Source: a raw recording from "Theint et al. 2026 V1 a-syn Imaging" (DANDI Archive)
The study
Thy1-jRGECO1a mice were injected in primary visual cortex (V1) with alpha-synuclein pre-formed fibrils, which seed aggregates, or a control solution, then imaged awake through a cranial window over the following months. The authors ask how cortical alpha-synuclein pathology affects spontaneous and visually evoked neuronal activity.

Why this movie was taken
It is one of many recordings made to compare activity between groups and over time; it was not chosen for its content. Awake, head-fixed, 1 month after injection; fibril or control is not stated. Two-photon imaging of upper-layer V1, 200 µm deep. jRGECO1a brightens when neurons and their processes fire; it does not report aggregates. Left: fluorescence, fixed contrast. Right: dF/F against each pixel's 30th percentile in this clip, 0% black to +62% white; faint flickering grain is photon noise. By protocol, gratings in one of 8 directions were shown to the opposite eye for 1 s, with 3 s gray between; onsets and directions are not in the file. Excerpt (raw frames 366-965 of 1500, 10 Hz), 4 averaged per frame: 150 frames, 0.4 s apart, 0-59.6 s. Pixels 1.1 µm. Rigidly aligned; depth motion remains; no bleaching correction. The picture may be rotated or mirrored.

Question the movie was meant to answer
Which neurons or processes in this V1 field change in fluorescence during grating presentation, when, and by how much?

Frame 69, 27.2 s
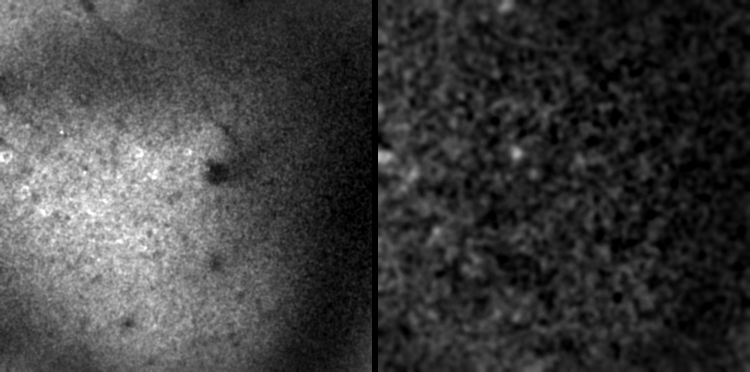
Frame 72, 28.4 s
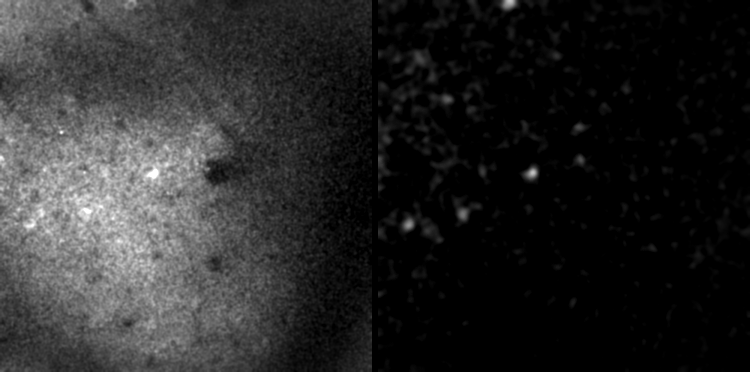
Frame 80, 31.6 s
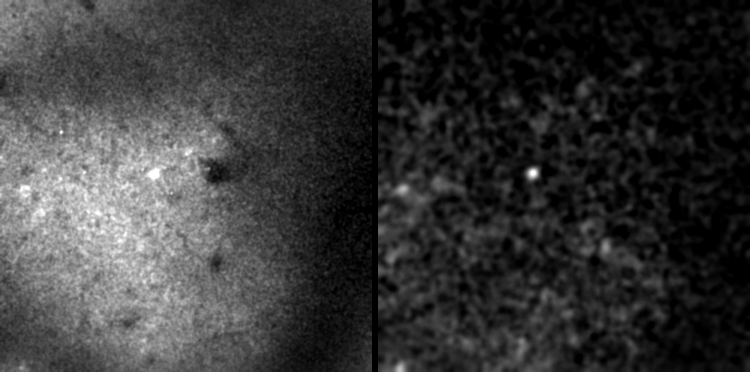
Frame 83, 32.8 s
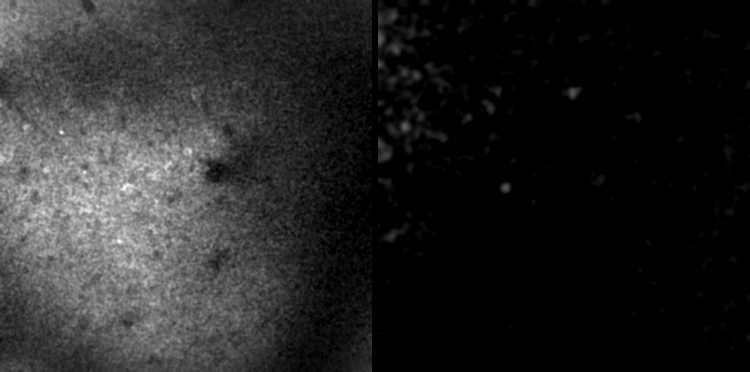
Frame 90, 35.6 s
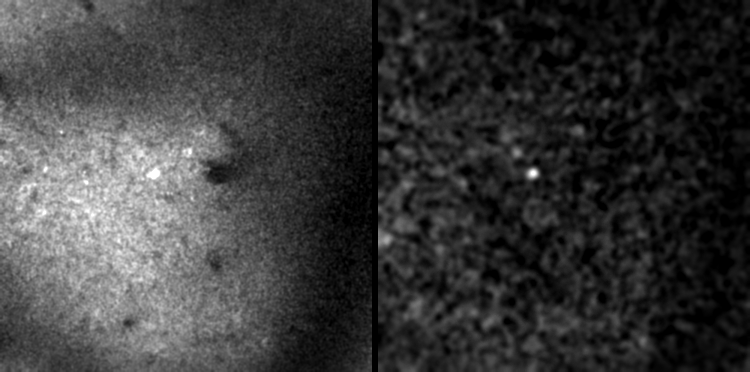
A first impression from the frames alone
The same small set of neurons seems to reappear together about 23.6 s apart, on cycles when the recurring neuron was absent or late. Seen: at 28.8 s the vessel-side ring is strong, with weaker signals in one deep soma and one edge soma. At 52.4 s the same three sites are active again with a similar ranking. A cell cut by the field margin is elevated shortly before each (27.2-28.4 s and 50.8 s). The recurring neuron gave no on-time flare in either cycle (27.2 and 51.2 s). Inference: a co-tuned ensemble preferring a direction that the recurring neuron answers poorly, or a spontaneously replayed assembly. The main alternative is that both moments are low-neuropil frames, so the brain may have returned to one shifted plane containing these cells.

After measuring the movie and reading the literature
Three neurons flash together twice, 24 seconds apart
In one minute of mouse visual cortex activity, the same three nerve cells brightened together twice, 23.6 seconds apart, but only one did so strongly, and equally good matches turn up by chance in a field of about 70 cells, so this is not evidence of a replayed group.

The tests that would settle this claim cannot be run: grating directions, the remaining 900 raw frames and a z-stack are not available. Those that could be run do not single this event out.

The reader's eye was good. At 28.8 s and 52.4 s, and in no other of 150 frames, a ring-shaped neuron beside the vessel, a deeper neuron and an edge neuron are all up together. A neuron cut by the top margin has its two large events just before. But only the vessel-side neuron is strong. The other two sit near 3 noise units and fall to 0.9-2.2 once changes in image structure are removed. The recurring neuron was late in the first cycle, not missing.

The grouping is loose. Of seven frames in which the vessel-side neuron is active, two include both partners; of six in which the partners are active together, two include it. The margin neuron leads by 0.4 s once and 1.6 s the other time. Averaging over 0.4 s can also make near events look simultaneous.

Taken alone, the triple looks unlikely (p about 0.005), but it was chosen after viewing. In the whole field the two moments rank 26th of 10,731 pairs, and all 1000 shuffles contain a better pair. Shuffles contain 7-34 triples as strong; the movie has 48.

That surplus deserves care. Before correction it appears in the main movie and in five of five others, survives whole-trial and local shifts, and is absent at cell-free locations. Yet removing six image-structure components abolishes it, while time-shifted copies mostly do not. Those components could hold motion, neural activity or both, so the surplus cannot be credited to shared tuning. For this pair itself, I saw no common plane shift, in a test that detects a 20% change of pattern and only marginally 10%. The brief flashes are normal for this indicator (PMC6181368).

Chance is therefore the most likely account (45%), then shared drive (32%): the neuropil follows a 4 s cycle and the events are about six trials apart, but 1.3-1.7 s after its peak. Motion gets 18% and a replayed group 3%.

What is seen is the co-activity of three cells, twice. Its cause is untested. Recurring groups in mouse V1 during gratings are already known (PMC8376248; PMC11015011), and nothing here adds to them. The source paper could not be read, and the injection group is unknown, so nothing bears on alpha-synuclein.

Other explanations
1. Ordinary shared drive (grating tuning, response to gray, or arousal), about 32%. For: a 4 s neuropil rhythm (57 times median power), V weakly locked to it (p = 0.022), trial 6 versus 12 ranks 2-10 of 91-105 depending on window; events about six trials apart; the field-wide excess survives whole-trial shifts, local 4-8 s shifts, and removal of trend and neuropil (46 against 13). Against: no onsets or directions in the file, so the decisive test cannot be run; events fall 1.3-1.7 s after the neuropil peak; V-D r = 0.06 (p = 0.30), V-E 0.21 (p = 0.03), D-E 0.23 (p = 0.04); the excess vanishes after removing six image-structure components (1 against 1.4 by z, p = 0.72; 9 against 5.7 by top 5%, p = 0.13), while shifted copies of the same components kept it by z (3 of 3 controls) and mostly by top 5% (2 of 3; p = 0.077 in the third). Those components may contain neural activity as well as motion.
2. Depth or in-plane motion (the reader's main alternative), about 18%. For: the regression result above; low neuropil in both frames (19th and 23rd percentile); one component raised in both (1.65 and 1.37 SD). Against: static residuals of the two frames are uncorrelated (-0.003; null -0.008 +/- 0.021), in a test that flags a shared 20% change of pattern (0.089) but only marginally 10%; anatomy loading 0.991 and 0.981 (mean 0.994); residual shifts under 0.4 px; V stays at 6.3 and 7.2 MAD after correction. No z-stack exists to settle it.
3. Spontaneously replayed assembly or fixed sequence, about 3%: two occurrences, unequal M leads, loose membership.
4. Repeated frames, saturation or display, under 2%: no identical consecutive frames (minimum mean difference 6 grey levels), 0.03% saturated pixels.
PROCESSING. Averaging four raw frames (0.4 s) makes events up to 0.4 s apart look simultaneous, so it could have produced apparent synchrony. The 30th-percentile baseline and damping affect only the right panel; my traces use the left. Excerpting leaves 15 trials and discards 900 of 1500 raw frames. Rigid alignment leaves depth motion.

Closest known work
Nearest: PMC8376248 (passages opened). Mouse V1 layer 2/3, spontaneous activity and drifting gratings; co-active groups recur above circular-shift surrogates and some last weeks. Same: area, kind of stimulus, recurrence and test. Differs: repeated 5 min sessions, one grating, many ensembles, not three cells seen twice. Nothing is left as new here.
PMC11015011 (passages opened): V1 ensembles to gratings in eight directions recur with orientation selectivity while other cells are inactivated; this resembles the reader's 'recurring neuron absent' idea, but that neuron flared in the first cycle. Differs: directions known, many repeats.
PMC6181368 (passages opened): Thy1-jRGECO1a kinetics and V1 grating responses, not ensembles.
PMC8643497 (passages opened): fibril-seeded mice, somatosensory cortex, higher whisking-associated correlation at 9 months; different area and age, and the group of this mouse is unknown.
PMC5539192 (abstract only): caveats in detecting replay.

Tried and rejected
My first reading, that a field-wide excess of repeats favours shared drive, is weakened: the excess is absent at cell-free locations and survives trend and neuropil removal, but vanishes with six in-register image-structure components. No single component removes it on both measures (the first lowers it to 14 against 9.1, p = 0.09, by z only). Plane return specific to this pair: not detected, sensitivity about 10-20%. Short flashes as a sign of motion: rejected (median next/peak ratio 0.41 over 125 peaks; half-decay 110-180 ms). The pair as an outstanding match: rejected, although planted strong three-cell repeats (z = 6) were found in 85% (joint count) and 95% (similarity) of 20 trials; power at the real strengths of D and E was not measured. The local-null p of 0.0 for the triple is not used, as too few distinct shifts exist. One run failed midway and was repeated. Cannot be run: same-direction test, full-recording test, z-stack match.

